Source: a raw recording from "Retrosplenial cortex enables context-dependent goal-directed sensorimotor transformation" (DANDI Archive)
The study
Thirsty head-fixed mice learn to lick for water after a 3 ms whisker deflection in only one of two alternating background noises; licking after a 10 ms tone is always rewarded. The authors ask how context changes cortical activity from sensation to movement.

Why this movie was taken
One of many recordings, not chosen for its content; a calcium-insensitive control to compare with calcium-indicator mice. Awake mouse PB199, left dorsal cortex through the cleared skull, widefield; single cells not resolved. Marker tdTomato (line inferred; file says jRGECO1a): changes reflect blood, movement or stray light, not calcium. One grey dF/F panel, -5.9% (black) to +3.7% (white), relative to each pixel's 25th percentile; no haemodynamic, motion or bleaching correction. Anterior right, lateral up, midline along bottom; may be rotated or mirrored. Top right corner is outside the brain. Approximate atlas positions (x from left, y from top, %): whisker S1 (36,42), tongue/jaw M1 (74,52), whisker M1/M2 (70,81), retrosplenial (43,90). 200 frames, 0.15 s each (15 raw frames averaged), 0-29.85 s; 27.8 µm pixels, enlarged 2x. Brown noise (whisker unrewarded). Events: whisker 2.9 s, lick ~3.3 s; no-stimulus trial 12.7 s, lick ~13.2 s; tone 23.0 s, lick ~23.4 s, water. Other movements unlisted.

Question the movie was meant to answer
Without a calcium signal, does brightness change around stimuli, licks or at other times, and if so where and how?

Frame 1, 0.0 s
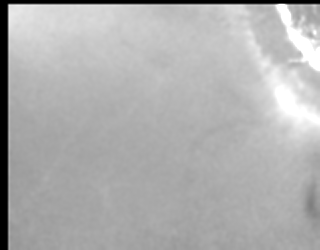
The dorsal cortex here carries tdTomato, whose fluorescence does not follow calcium, so spiking cannot brighten it directly. Neurons still affect the signal through blood: in awake mice, active tissue and arousal dilate pial and penetrating arterioles (onset about 0.6 s after locomotion starts in somatosensory cortex, PMC7556878), and the added haemoglobin absorbs excitation and emitted light, dimming the fluorophore. Constriction or venous emptying does the reverse. Licking, whisking and postural effort can also shift the brain under the skull. The whisker deflection, the tone and the licks will test how much of this appears as apparent activity in whisker S1, the motor areas or the whole hemisphere.

Now, 2.9 s before the whisker stimulus, most of the cortex is near its own low reference level, slightly above it, and neither whisker S1 nor tongue/jaw M1 stands out. The posterolateral cortex is 1 to 2% brighter than the medial cortex, perhaps from lower local blood volume, though stray light could do this. Faint branching lines probably mark surface vessels. The strongest departures hug the anterolateral border, where saturated bands and the dark streak further medially fit a slightly displaced brain or tissue edge better than blood flow. One frame cannot separate these causes.

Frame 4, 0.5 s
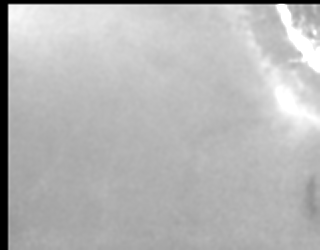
The hemisphere brightens slightly as a whole, well before any listed stimulus or lick, so this is background physiology and not a response to the task. Most of the cortex rises by roughly 0.3 to 0.5%, mainly by 0.3 s and then levelling off. Whisker S1, tongue/jaw M1 and retrosplenial cortex rise together, and the posterolateral cortex stays brightest.

A small fall in blood volume, with less haemoglobin absorbing light, would brighten tdTomato this broadly. It could be part of slow vasomotion or an arousal change, or a pressure shift with breathing. Heartbeats are largely averaged out within each 0.15 s frame. A change in illumination or stray light could look the same.

The bright anterolateral bands keep their position and shape, which argues against a large brain shift. The two faint posterior vessels also hold nearly the same contrast throughout, about 0.1% above the tissue beside them, so nothing here shows a change in vessel filling or focus. In an indicator mouse, a rise like this could pass for weak, widespread activity.

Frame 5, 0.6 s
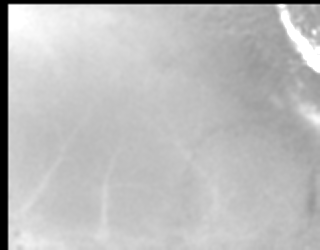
The brain probably shifts or tilts slightly under the skull here, most likely from an unlisted movement or postural effort, since the first stimulus is still over 2 s away. Within one 0.15 s frame, anterolateral cortex dims by about 1% and the inner bright band along its border mostly collapses, while posterolateral cortex brightens by about 0.5% and medial cortex by roughly 1%, most near the posterior midline (about 1.5%). Opposite changes at the two ends, this abruptly, fit tilt, focus change or altered stray light better than arteriolar muscle, which acts more slowly.

Long branching vessels now stand out as bright lines in medial cortex. They lack obvious dark partner edges, so defocus spilling neighbouring tdTomato light over them is possible. They also run toward the midline as draining veins do, and passive emptying of surface veins, as pressure changes with effort, would brighten them together with the tissue around them. The inner band's collapse weakens my earlier argument from stable bands against movement. Calcium cannot explain this pattern, yet in an indicator mouse it could resemble posterior activation with frontal suppression.

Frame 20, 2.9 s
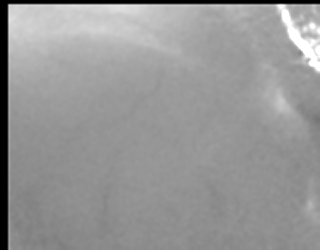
The brain probably settles back after the brief shift at 0.6 s, and the cortex then stays dimmer until the whisker stimulus. Most of the reversal is over by 0.9 s: the hemisphere dims, the bright medial vessels almost vanish and the anterolateral patch returns. Recovery that fast supports tilt or defocus over arteriolar dilation.

By 1.4 s the medial cortex has dimmed further, and it now lies roughly 1.5% below its 0.6 s level, with some vessels faintly dark. A modest rise in blood volume after movement or arousal could add this slower part, since haemoglobin absorbs most along vessels, but refocusing would also darken them.

A curved bright border sharpens posterolaterally from 1.4 s, while the anterolateral patch holds until 2.4 s and fades by 2.9 s. These opposite edge changes suggest another small displacement, perhaps unlisted movement. Whisker S1 shows no focal change at stimulus time, though this frame is too early to judge any blood response.

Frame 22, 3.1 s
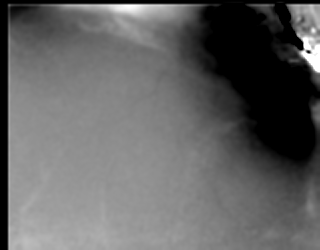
The mouse is probably already moving toward its lick, and tissue at the anterolateral edge of the cortex is being displaced or shaded. A narrow dark wedge appears there just after the whisker stimulus, replacing the bright patch; by the next 0.15 s frame it is a broad band at or below the -5.9% limit, just before the lick is registered at about 3.3 s. Arterioles could hardly dim tdTomato this much, this fast. Jaw opening, facial muscle pull or a postural effort could tilt the brain (in other work licking and chewing are described as strong drivers of brain movement, PMC12119086), or a moving face or paw could alter the light; the lick's timing cannot separate these, nor a reaction to the whisker deflection itself.

Tongue/jaw M1 lies on the flank of this band and loses roughly 3.5%, while medial posterior cortex brightens slightly and its vessels reappear as bright lines. That resembles a stronger version of the 0.6 s pattern, supporting movement for both. Whisker S1 shows no distinct focus, only a shallow slope toward the dark band. In an indicator mouse, this could pass for motor suppression before licking.

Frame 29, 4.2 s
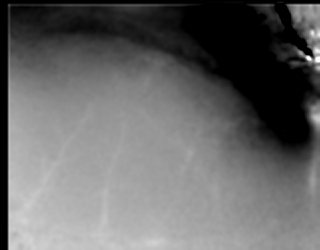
The mouse's movement around the lick probably tilts or shades the whole lateral side of the cortex, so the anterolateral disturbance described at 3.1 s was only its start. By 3.6 s the band at or below -5.9% runs along the entire lateral border, and even medial cortex is 1 to 1.5% dimmer. More than half of this band lifts between 3.9 and 4.1 s, within a single frame, then anterolateral cortex darkens again at 4.2 s while posterolateral cortex keeps recovering. Arterioles do not reverse this fast. Continued jaw, facial or postural movement could, though the averaging would blur individual licks.

Whisker S1 dims to about -3% and returns to about -0.5%, but only as part of the lateral-to-medial gradient, with no focus of its own. Tongue/jaw M1 is almost engulfed, reaching about -5.6% at 3.6 s beside a bright vessel, while medial vessels fade at 3.6 s and return, fitting changes in tilt or focus. By 4.2 s medial posterior cortex is about 1% brighter than at 3.1 s; lower blood volume might contribute, but tilt could suffice.

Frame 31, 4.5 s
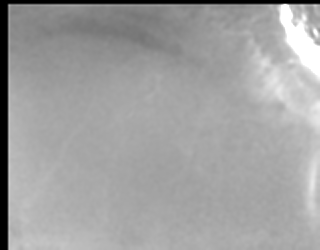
The brain probably settles back as the movement around the lick subsides, since the anterolateral loss disappears within about 0.3 s, too fast for arterioles to drive. By 4.3 s only a ragged strip remains dark, and by 4.5 s a bright patch replaces it, much like the one before the stimulus. Tongue/jaw M1 recovers by about 3% to near its reference, so its earlier dimming belonged to this edge disturbance.

As the lateral side brightens, medial posterior cortex loses 0.3 to 0.5% and its bright vessels lose about half their contrast. This opposite shift favours tilt and refocusing. Shading alone should dim vessels and neighbouring tissue in proportion, though stray light could add to it. It also weakens the blood-volume explanation I offered for medial brightening at 4.2 s.

Whisker S1 sits near its reference with no focal dimming 1.6 s after deflection, when a sensory blood response is often visible in other work; a small one could still be hidden by the movement.

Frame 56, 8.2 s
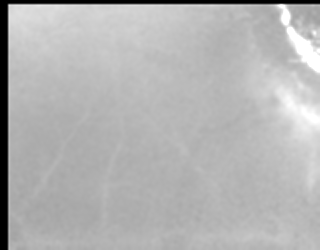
Blood volume across the dorsal cortex may rise after the lick-related movement, then fall below its earlier level. By 5.1 s whisker S1 and retrosplenial cortex have dimmed by roughly 0.7% and tongue/jaw M1 by 0.4%, and medial vessels turn dark, as expected if dilated or refilled vessels carry more absorbing haemoglobin. Whisker S1 stays dim at 5.7 s, although tongue/jaw M1 has already recovered and vessel contrast has faded, so focus or pressure also contributes.

Recovery toward the reference by 6.8 s is broken at 6.9 s, when the whole cortex drops by about 0.5% within one frame and the anterolateral cortex turns rippled and dark; this abrupt step looks like an unlisted movement. The clearest rise comes after it, about 1% everywhere between 7.4 and 7.8 s, and the cortex holds that level to 8.1 s, ending above its 4.5 s level with bright vessels.

The anterolateral edge behaves separately: its patch saturates from 5.4 s, gives way to a dark band at 7.0 s and returns by 7.7 s. Whisker S1 still shows no focus, but in an indicator mouse the slow dip and rebound could pass for widespread suppression, then activation.

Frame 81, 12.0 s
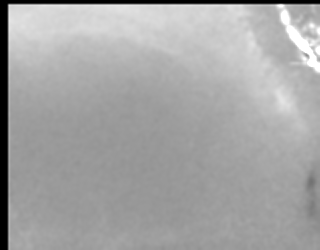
The mouse probably makes further unlisted movements, with blood-volume changes mixed in, so the cortex fluctuates without any stimulus or recorded lick. By 8.9 s the hemisphere dims by about 1% and its bright vessels nearly vanish. From 9.0 to 9.3 s anterolateral cortex darkens, and at 9.0 and 9.4 s it shows a rippled texture, as expected when fixed tissue detail shifts against its reference image.

The whole hemisphere then brightens by about 2% between 9.2 and 9.9 s, whisker S1, tongue/jaw M1 and retrosplenial cortex together, with vessels turning bright, and loses it all again by 10.8 s as they turn dark. Tissue and vessels rising and falling as one would fit blood leaving and returning, but the rise begins as the displaced edge recovers, so movement is at least its trigger. A saturated band fills the posterolateral border from 9.9 s and fades by 10.8 s as the anterolateral patch saturates, which fits tilt or stray light better than vessel dilation.

At 11.4 s medial cortex jumps by nearly 1% in one frame and one vessel turns faintly bright; by 12.0 s it has faded. Swings this abrupt weaken my slow blood-volume reading at 8.2 s. By 12.0 s whisker S1 is at its reference, inside a broad dim zone bounded by brighter lateral cortex, which in an indicator mouse could pass for central suppression.

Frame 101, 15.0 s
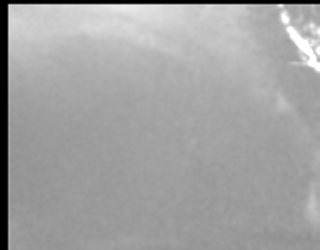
The whole dorsal cortex brightens before a lick with no stimulus to drive it, probably because blood volume falls or the brain shifts in focus as the mouse prepares to move. The rise has begun by 12.4 s, before the trial starts at 12.7 s. By 13.0 s whisker S1 and retrosplenial cortex are about 1.5% brighter and tongue/jaw M1 about 0.9%, just ahead of the lick; they return near reference by 14.6 s.

Posterior medial vessels brighten and fade with the tissue, as emptying veins should, and this slower course suits blood flow. A curved vessel beside tongue/jaw M1 does the opposite, darkening as they brighten. An artery dilating while veins empty would look like this; displacement could too. The anteromedial edge switches from dark to bright by 14.0 s and stays so, perhaps a postural shift.

No broad dark lateral band is seen around this lick, so licking alone probably did not cause the one at 3.1-4.2 s, weakening my jaw explanation. In an indicator mouse, this could pass for widespread preparatory activity.

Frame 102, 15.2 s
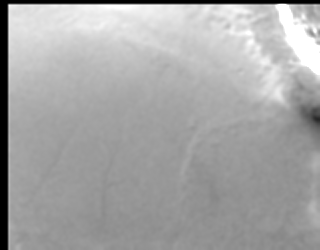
The brain probably shifts or tilts abruptly under the skull, about 2 s after the last listed lick, so an unlisted movement is the likely cause. Within one 0.15 s frame, the anterolateral cortical border gains a ragged, beaded bright edge, the saturated rim outside the brain widens, and a dark patch appears at the anterior edge. Arterioles could not redraw the margin this fast, and the fine texture fits tissue detail sliding against its reference image.

Two posterior branches turn faintly dark while the curved one beside tongue/jaw M1 turns bright, in the same frame. A uniform change in blood volume, or equal defocus, should push them all the same way. At this speed tilt or sideways displacement fits best, yet the same vessels also opposed each other during the slow rise at 13 s, with signs reversed, so arteries and veins filling differently cannot be dismissed.

Lateral cortex brightens by 0.5 to 0.8%, but whisker S1 and tongue/jaw M1 stay near reference without a focus. In an indicator mouse, the bright border could pass for local frontal activation.

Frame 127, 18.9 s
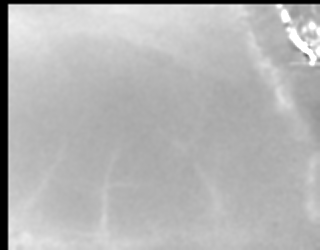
The mouse's movement probably peaks and ends here, and the brain then settles for about 2 s into a steadier position, perhaps with less blood in it. At 15.8 s the lateral and anterolateral border saturates above +3.7%, and most of this is gone by 16.4 s. The region that went dark around the first lick now goes bright without a listed lick, so the sign probably depends on the direction of tilt or on stray light.

At 16.8 s the anterolateral edge loses over 2% within one frame as medial posterior cortex and its vessels brighten, and a second step follows at 17.2 s, so the posterior branches have turned from dark to bright and the curved vessel near tongue/jaw M1 has vanished. Medial cortex is about 1% brighter by 17.7 s. Vessels and tissue stay bright until 18.3 s; by 18.9 s the vessels have lost about a third of their contrast while the rim stays narrow, so falling then recovering blood volume may contribute alongside focus.

The anteromedial edge is dark at 17.1 s and bright again by 18.9 s, so the shift I suggested at 14.0 s did not last. Whisker S1 shows no focus.

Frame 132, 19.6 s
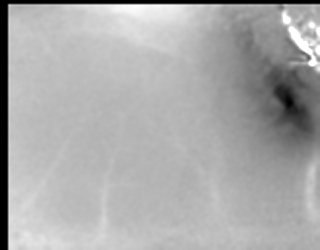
The mouse probably makes another abrupt movement here, more than 3 s before the tone, that tilts the brain or alters the light reaching it. Anterolateral cortex keeps its beaded bright edge until 19.2 s. One 0.15 s frame later a dark patch replaces it, passing the -5.9% limit at 19.5 s and partly lifting by 19.6 s, far too fast for arterioles.

The opposite side swings the other way: lateral and posteromedial margins saturate at 19.5 s, and whisker S1 gains nearly 1%, then loses most of it, without a focus. Tongue/jaw M1 lies on the dark patch's flank and loses about 1%. Medial vessels brighten a little further with the posterior tissue and weaken with it at 19.6 s, so both rise and fall together. Emptying of veins toward the midline, pushed by effort, could add to the posterior gain, but the lateral loss needs tilt or uneven light.

No lick is listed, so a loss like that at 3.1 s does not require one. In an indicator mouse, this could pass for frontal suppression with posterior activation.

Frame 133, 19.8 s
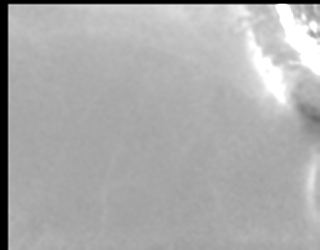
The brain probably swings back in the opposite direction as the movement at 19.5 s continues or rebounds. Within one 0.15 s frame, the dark anterolateral patch gives way to a ragged band saturated above +3.7%, a swing of almost 6% that arterioles cannot produce. The rim outside the brain widens and a small dark patch remains at the anterior edge, the same combination as at 15.2 s, so the brain may be revisiting a similar displaced position. Its fine, jagged outline fits tissue detail sliding against the reference image better than a lighting change alone.

The posterolateral margin loses its brightness, whisker S1 dims by about 0.5% and retrosplenial cortex by about 1%, without a focus, while tongue/jaw M1 rises by 0.7%. All the bright medial vessels fade together to a trace, as does the excess in the tissue around them. A return of blood to medial veins or refocusing would both do this, and this frame cannot tell them apart. In an indicator mouse, this could pass for frontal rebound activation.

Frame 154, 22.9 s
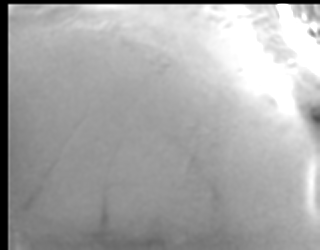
The cortex first completes its rebound: by 19.9-20.1 s the anterolateral band is broadly saturated, whisker S1 has fallen to -0.4% and retrosplenial cortex to about -1.1%, and the posterior vessels are dark. Blood volume across the dorsal cortex probably then falls and rises again over about 2.5 s, while unlisted movements displace the brain on top of it. By 21.0 s whisker S1 and retrosplenial cortex have climbed about 2% from that trough and tongue/jaw M1 about 1%, with an oblique vessel beside whisker S1 bright and the curved one by tongue/jaw M1 dark; by 22.5 s the tissue is back near reference and the posterior vessels are dark. This pace suits blood flow, but vessels differing in sign means that unequal filling, focus or displacement contributes.

The anterolateral edge moves faster: it saturates at 21.1-21.3 s, fades by 21.9 s and saturates again within one frame at 22.8 s, before the tone, so the tone cannot have started this movement. At 22.9 s several medial branches are dark and the dark anterior patch seen at 15.2 and 19.8 s is back, supporting a recurring displacement. In an indicator mouse, this could pass for frontal activation, and tongue/jaw M1 catches its flank.

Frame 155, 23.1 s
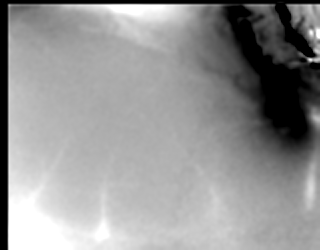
A movement that was already under way at 22.8 s, before the tone, probably reverses here and tilts the brain the opposite way, ahead of the lick at about 23.4 s. Within about 0.15 s, the anterolateral border swings from above +3.7% to below -5.9%, while the posteromedial margin saturates bright. No arteriole acts this fast or this strongly. The same opposed pattern appeared at 19.5 s without a listed event, so the tone is not required; a reaction to the tone, preparation to lick or coincidence would all fit the reversal.

Posterior medial vessels flip from dark to bright, flaring near the midline, and retrosplenial cortex gains roughly 2.5%. Their course toward the midline suggests veins draining to the sagittal sinus, which in other work lose haemoglobin early in locomotion, before the cortex fills (PMC11931294). Emptying under pressure could therefore add to tilt or refocusing. Tongue/jaw M1 loses roughly 2.5% on the dark band's flank, and whisker S1 rises only slightly, without a focus. In an indicator mouse, this could pass for tone-evoked retrosplenial activation with motor suppression before the lick.

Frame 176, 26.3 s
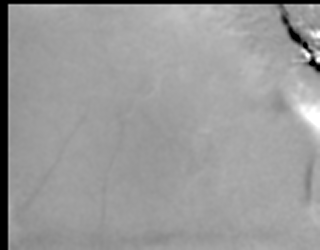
The mouse is probably drinking, and sustained jaw, facial or postural effort seems to hold the brain tilted or the light altered for about 2 s after the rewarded lick. The disturbance comes in two waves. The lateral loss eases briefly at 23.6-23.7 s, when medial posterior cortex, including retrosplenial cortex, exceeds +3.7%; by 24.1 s that excess shrinks while the loss at or below -5.9% spreads over most of the lateral border. This resembles 3.6 s but stays nearly steady from 24.6 to 25.2 s, then largely lifts by 25.8 s. A drinking bout could explain the longer hold, partly reviving my jaw explanation, though the mouth is not seen.

Tongue/jaw M1 follows the band, recovering to -0.6% at 23.7 s and sinking to about -4% at 24.9 s. Paired bright and dark ripples beside it fit tissue sliding against its reference, so that loss is not a clean blood response. Whisker S1 rises, then falls, without a focus.

By 26.3 s the cortex is nearly uniform near reference and posterior vessels are faintly dark. Dilation after movement could contribute, but so could refocusing. In an indicator mouse, this could pass for reward-related retrosplenial activation with lasting lateral suppression.

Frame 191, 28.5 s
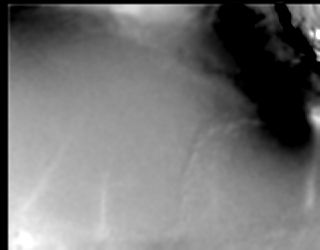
Blood volume across the dorsal cortex may fall briefly, before a new series of fast movements tilts the brain more than 3 s after the rewarded lick. Between 26.3 and 27.3 s whisker S1, tongue/jaw M1 and retrosplenial cortex brighten together by roughly 1 to 1.5%, and posterior vessels go from faintly dark to bright, as expected when absorbing haemoglobin leaves. Refocusing could do the same.

The anterolateral border moves faster: it saturates at 27.0 s, shrinks, saturates more broadly at 27.8 s as medial tissue dims, and is below -5.9% by 28.5 s, while the posteromedial margin saturates. This repeats the opposed pattern of 19.5 and 23.1 s, too fast for arterioles. With neither tone nor listed lick nearby, it weakens a task-specific explanation; unlisted licking remains possible.

The posterolateral cortex also darkens strongly, so the disturbance is more than a simple front-to-back tilt. Paired bright and dark vessel edges beside tongue/jaw M1 show displacement there. Whisker S1 ends near reference without a focus.

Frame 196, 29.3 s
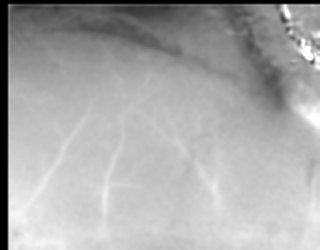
The mouse's movement probably peaks and then subsides, so the brain swings back, while vessels and tissue brighten in a way that suggests lower blood volume or changed focus. By 28.8 s the loss below -5.9% runs along nearly the whole lateral border, as at 3.6 and 24.1 s but without a listed lick. Most of it lifts by 29.1 s, too fast for arterioles.

Medial vessels lengthen and brighten from 28.7 to 29.3 s, with fine branches emerging, while the curved vessel beside tongue/jaw M1 turns dark. From its low at 28.6 s whisker S1 gains roughly 2% without a focus and tongue/jaw M1 about 4.5%, as its dark flank retreats. Surface veins emptying with effort could brighten the medial vessels; defocus could too, but should not darken the curved one. At 4.5 s vessels faded as the lateral loss lifted, so vessel contrast is not tied to that loss alone. The ripples beside tongue/jaw M1 vanish and the anteromedial edge flips from bright to dark, which fits displacement.

In an indicator mouse, this could pass for lateral suppression followed by widespread activation.

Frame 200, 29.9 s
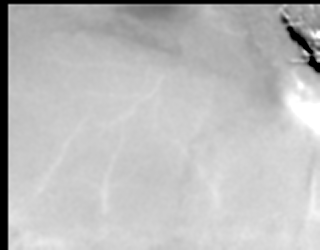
The brain probably finishes swinging back after the movement and may stay in a shifted position, so the recording ends without a return to its reference state. The rest of the anterolateral loss disappears by 29.4 s, within one 0.15 s frame, too fast for arterioles. Whisker S1 and tongue/jaw M1 gain 0.7 to 0.9% with the surrounding cortex, then level off. The anterior bright patch expands while the margin outside the brain flips from bright to dark, which fits a lasting displacement.

The long posterior vessels fade gradually, an oblique vessel beside whisker S1 brightens, and the curved vessel beside tongue/jaw M1 stays dark. Uniform blood emptying cannot do all three; regional refocusing or displacement could, and so could arteries and veins filling at different times.

Across the movie, calcium-insensitive tdTomato drifted slowly by about 1-2% in much of the cortex. Fast episodes went further, to -3% in whisker S1, beyond -5% in tongue/jaw M1 and above +3.7% in retrosplenial cortex, with clipping at the edges, with and without listed licks. Whisker S1 never showed a clear focal response, so in indicator mice a broad or edge-linked signal alone would be weak evidence of neural activity.

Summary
In this cortex tdTomato reports no calcium, so its brightness follows blood absorbing light, brain movement and stray light. Two timescales appeared. Fast changes, within one or a few 0.15 s frames, swung the anterolateral border beyond the display limits: dark from 3.1 to 4.2 s, bright at 15.8 s, dark at 19.5 s, bright at 19.8 and 22.8 s, and dark again at 23.1 and 28.5 s. They pulled whisker S1 to -3% and tongue/jaw M1 beyond -5%. Fine tissue texture changed with many of them, so the brain probably tilted or slid under the skull as the mouse moved. After the rewarded lick the lateral loss held from about 24.1 to 25.2 s, perhaps during drinking. Slower changes of about 1-2% raised or lowered whisker S1, tongue/jaw M1 and retrosplenial cortex together, as at 7.4-8.9, 9.2-10.8, 12.4-14.6, 20.1-22.5 and 26.3-27.3 s. Posterior medial vessels brightened and darkened with the medial tissue, so blood volume probably contributed, but focus changes also fit. The recording ended with medial cortex still brighter than its reference and the edges probably displaced.

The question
Yes, brightness changes without a calcium signal, but the movie answers only partly. It shows clearly where and how: strong changes of either sign along the lateral and anterolateral border, opposite swings in posteromedial cortex (19.5, 23.1, 28.5 s), and weaker hemisphere-wide drifts. Dark lateral bands accompanied the licks near 3.3 and 23.4 s (3.1-4.2 and 23.1-25.2 s) but not the one at 13.2 s, and one recurred without a listed lick at 28.8 s. The edge was already moving at 22.8 s, before the tone. Whisker S1 showed no focal change in the frame after the whisker stimulus (below 0.05%), where two indicator mice of the same study showed focal brightening of 0.5-1.3% on four whisker trials; a later, small blood response could be hidden by the movement. One trial per type cannot establish time-locking, and the causes remain unseparated.

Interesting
1. Anterolateral loss with posteromedial gain recurred at 19.5, 23.1 and 28.5 s, with and without listed events, and two other control mice showed it without licking, so it belongs to the preparation and not to this animal's task. Body or jaw effort could drive it by pressure or pull; licking and chewing are described as strong drivers of brain movement (PMC12119086). Movement is fairly likely, its source unknown. Raw-image registration with face and body video and muscle recordings would test this.

2. Vessels did not change together. The posterior ones, running to the midline like draining veins, followed medial tissue throughout (correlation about 0.7 to 0.9), while a curved vessel beside tongue/jaw M1 went the opposite way (about -0.6 to -0.8), in slow rises as well as fast jumps. Veins emptying while an artery dilates would do this, and draining veins do lose haemoglobin early in locomotion (PMC11931294); regional focus or displacement, shown by paired bright and dark edges at times, would too. Confidence is low. Simultaneous green reflectance, or two-photon imaging of an intravascular dye, would separate them.

3. The cortex brightened broadly from 12.4 to 13.0 s, before the unprompted lick. Falling blood volume during preparation or arousal could cause this, but a larger rise at 9.2-9.9 s had no lick, so coincidence is quite possible. Averaging many spontaneous licks with pupil and reflectance recordings would tell.

